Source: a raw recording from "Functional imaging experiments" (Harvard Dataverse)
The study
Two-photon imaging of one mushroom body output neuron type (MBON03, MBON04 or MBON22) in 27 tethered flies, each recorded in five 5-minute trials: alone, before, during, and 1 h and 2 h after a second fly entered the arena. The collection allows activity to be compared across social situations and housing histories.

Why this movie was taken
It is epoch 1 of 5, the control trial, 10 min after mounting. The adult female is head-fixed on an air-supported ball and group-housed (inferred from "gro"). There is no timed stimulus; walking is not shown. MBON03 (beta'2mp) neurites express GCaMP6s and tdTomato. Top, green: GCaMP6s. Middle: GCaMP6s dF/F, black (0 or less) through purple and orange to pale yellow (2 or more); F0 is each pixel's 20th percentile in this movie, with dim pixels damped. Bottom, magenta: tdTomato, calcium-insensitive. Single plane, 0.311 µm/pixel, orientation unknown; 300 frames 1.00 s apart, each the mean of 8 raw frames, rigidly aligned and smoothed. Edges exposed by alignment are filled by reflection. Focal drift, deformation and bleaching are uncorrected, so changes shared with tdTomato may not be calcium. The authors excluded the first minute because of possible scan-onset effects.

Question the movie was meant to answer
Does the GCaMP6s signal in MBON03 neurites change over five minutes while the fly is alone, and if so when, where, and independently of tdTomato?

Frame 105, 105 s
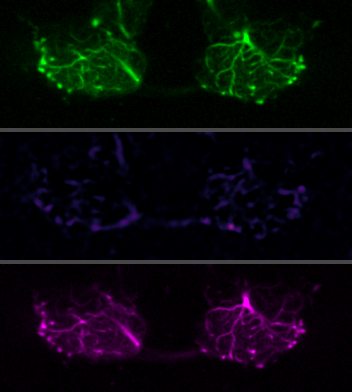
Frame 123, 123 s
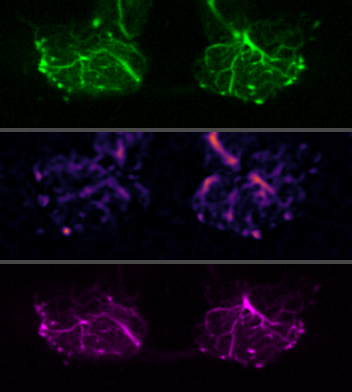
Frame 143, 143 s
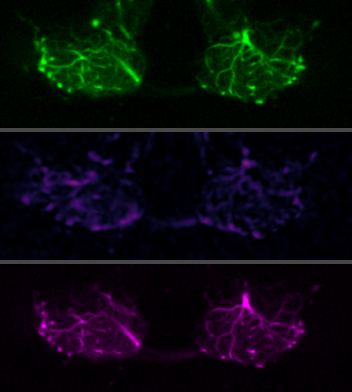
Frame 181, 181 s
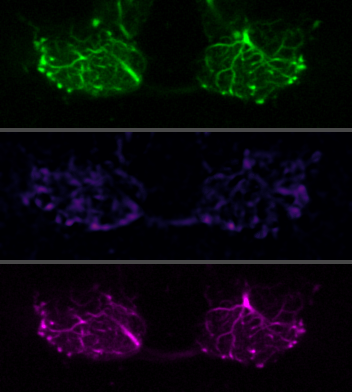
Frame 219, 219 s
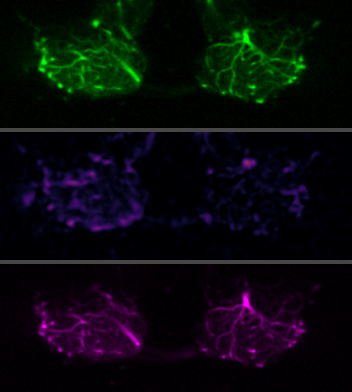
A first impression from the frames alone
The two MBON03 arbors rise and fall together for seconds without any stimulus, while tdTomato stays nearly flat. Seen: both interiors fill and empty diffusely together. GCaMP6s changes 11-17% at 130-140 s and between 197 and 213 s with nearly the same tdTomato layout. Over the trial the sides correlate at about 0.55 with no lag at one-second sampling, even after removing what tdTomato predicts. Established: each hemisphere has its own MBON03, so shared Kenyon cell drive, dopamine or behavioural state is the natural candidate. Inference: the signal may be global spontaneous drive. GFP-based sensors are also pH-sensitive, so a shared brain pH or CO2 fluctuation could give the same diffuse, bilateral, tdTomato-independent pattern.

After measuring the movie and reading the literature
Left and right MBON03 arbors often fluctuate together
In one fly given no timed stimulus, the calcium-sensor signals of the left and right branches of a memory-output neuron type often rise and fall together over a few seconds, in 5 of 5 recordings of that fly, and image movement does not explain it, but about half of the individual swings are not clearly shared.

MBON03 is one output neuron per hemisphere, with dendrites in the opposite lobe. The first reader saw its two arbors brighten and dim together in an unstimulated fly while tdTomato stayed nearly flat. That is there, but it is partial. The tests that would settle the cause (a calcium-insensitive green sensor, walking, other flies) could not be run.

Between frames 130 and 136 green falls 11.6% left and 10.4% right, then recovers 13.0% and 9.7% by frame 140; tdTomato moves by at most 2.3%. Frames 197 and 213 are a poor example: focus changes and tdTomato drops 5% on the right.

Focus is the main danger, since detrended tdTomato also correlates between sides, at 0.65. After cross-validated removal of tdTomato brightness and image shape, green still correlates at 0.57 at zero lag (shift-null maximum 0.32), and at 0.62-0.69 in four of four other recordings of the same fly. When the correction is built from half the pixels and tested on the other half, green gives 0.59-0.73; tdTomato treated as the signal gives -0.06 to 0.26 with about a tenth of the amplitude, and an injected 5% signal is recovered. Left and right from mismatched recordings give 0.10 on average, at most 0.33.

The sharing is incomplete. In this movie 13 of 28 left and 14 of 27 right excursions were matched on the other side; over five movies, 86 of 154 and 83 of 152. About a fifth went the opposite way. Within this trial the correlation ranges from 0.37 to 0.85.

Nearly every arbor pixel follows the opposite arbor; dark background does not. The neurite entering from the top follows less than thick arbor branches in 10 of 10 comparisons, with separated intervals in 5; but it and the haze around it still follow in 4 of 10 each. This speaks against laser gain and mildly against brain-wide pH. Local pH is open.

The best explanation is partly shared ongoing calcium activity (about 70%). Its source is inferred: dopamine neurons mostly innervate both sides, and walking activates much of the fly brain, but my image-motion proxy showed no consistent link.

The record says nothing about left-right correlation and the paper could not be found. Ten narrow searches turned up no report of resting left-right correlation in MBON03. The nearest paper opened, PMC10168698, makes bilateral ongoing activity expected. What remains is a modest new case in one fly, with a practical point: hemispheres sometimes counted as independent may not be.

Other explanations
1. Leftover focus/motion artefact as the whole cause, about 8%. For: tdTomato is correlated between sides (0.18-0.65 detrended), tdTomato shape predicts up to 85-89% of green in the 2 h movie, tdTomato pseudo-signal keeps r=0.26 in this movie, and peaks at 159-161 here and 215 in the 2 h movie sit on tdTomato dips. Against: that pseudo-signal has SD 0.6% against 4-6% for green and r near 0 in the other four movies; effect survives calm, matched and sharpness-corrected tests.
2. Shared pH/CO2 or other sensor-level change, about 15%. For: diffuse, bilateral, independent of tdTomato; haze and neurite also follow in 4 of 10 cases each. Against: lower gain in the neurite in 10 of 10, clearly in 5 of 10. Local pH change with neuropil activity is not excluded. No GFP control exists.
3. Laser/detector gain or stray light, <3%. Against: flat background, calm-frame tdTomato does not follow enough.
4. One labelled cell in both arbors (off-target MBON-beta'2mp_bilateral), about 4%. MB002B labelled extra MBONs with some reporters; the driver here is not stated in the record. The visible commissure has low gain (0.07-0.22).

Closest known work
Nearest opened: PMC10168698 (Aimon 2023; passages read). Same: unstimulated, widespread calcium co-activation tied to walking, with a list of components that includes Beta2/Beta'2; it also cites mushroom-body dopamine neurons that follow walking. Differs: not MBON03, organised around walking, no left-right correlation of one MBON type in the passages read. Left as new: only the measured left-right co-fluctuation in MBON03 at rest, in one fly.
PMC4273437 (Aso 2014; passages): anatomy; one cell per hemisphere, dopamine neurons mostly bilateral within a compartment.
PMC4416108 (Owald 2015; passages): odour responses of M4/6 neurons, hemispheres treated as independent n.
PMC12889419 (larval preprint; opening passages): larval, odour-evoked; symmetric modulatory inputs, some lateralised MBONs.
Not opened, from memory, leads only: Cohn 2015, Hige 2015, Mann 2017, Zolin 2021.

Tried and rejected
Raw L-R correlation (0.56) as evidence: rejected, tdTomato L-R is 0.95 raw. Green/red ratio correlation (0.65-0.89): rejected, tdTomato bleaching creates it. Motion-triggered and motion cross-correlation: no consistent effect. Red gain near zero in a check: uninformative by construction. Strict confinement to the arbor: rejected, neurite and haze gains exceed zero in 4 of 10 each. My first version misreported which neurite intervals separate; corrected here. Green-to-red bleed-through: left calm slope 0.15-0.16 in 5 of 5 movies, right 0.01-0.16, so possible but not shown. Frames 265-270 are misregistered; frames 263-300 were excluded in the main movie. 197 v 213 is a weak example.
Could processing have made it? Averaging 8 raw frames and smoothing cannot couple arbors some 50 pixels apart in green without doing so in tdTomato; both sides lie in the same frames, so lags under 1 s are invisible. Rigid alignment is estimated on tdTomato and applies to both sides; the tdTomato pseudo-signal control bounds that error at SD about 0.6%. The dF/F panel exaggerates edges under focus change and was not used for any number.

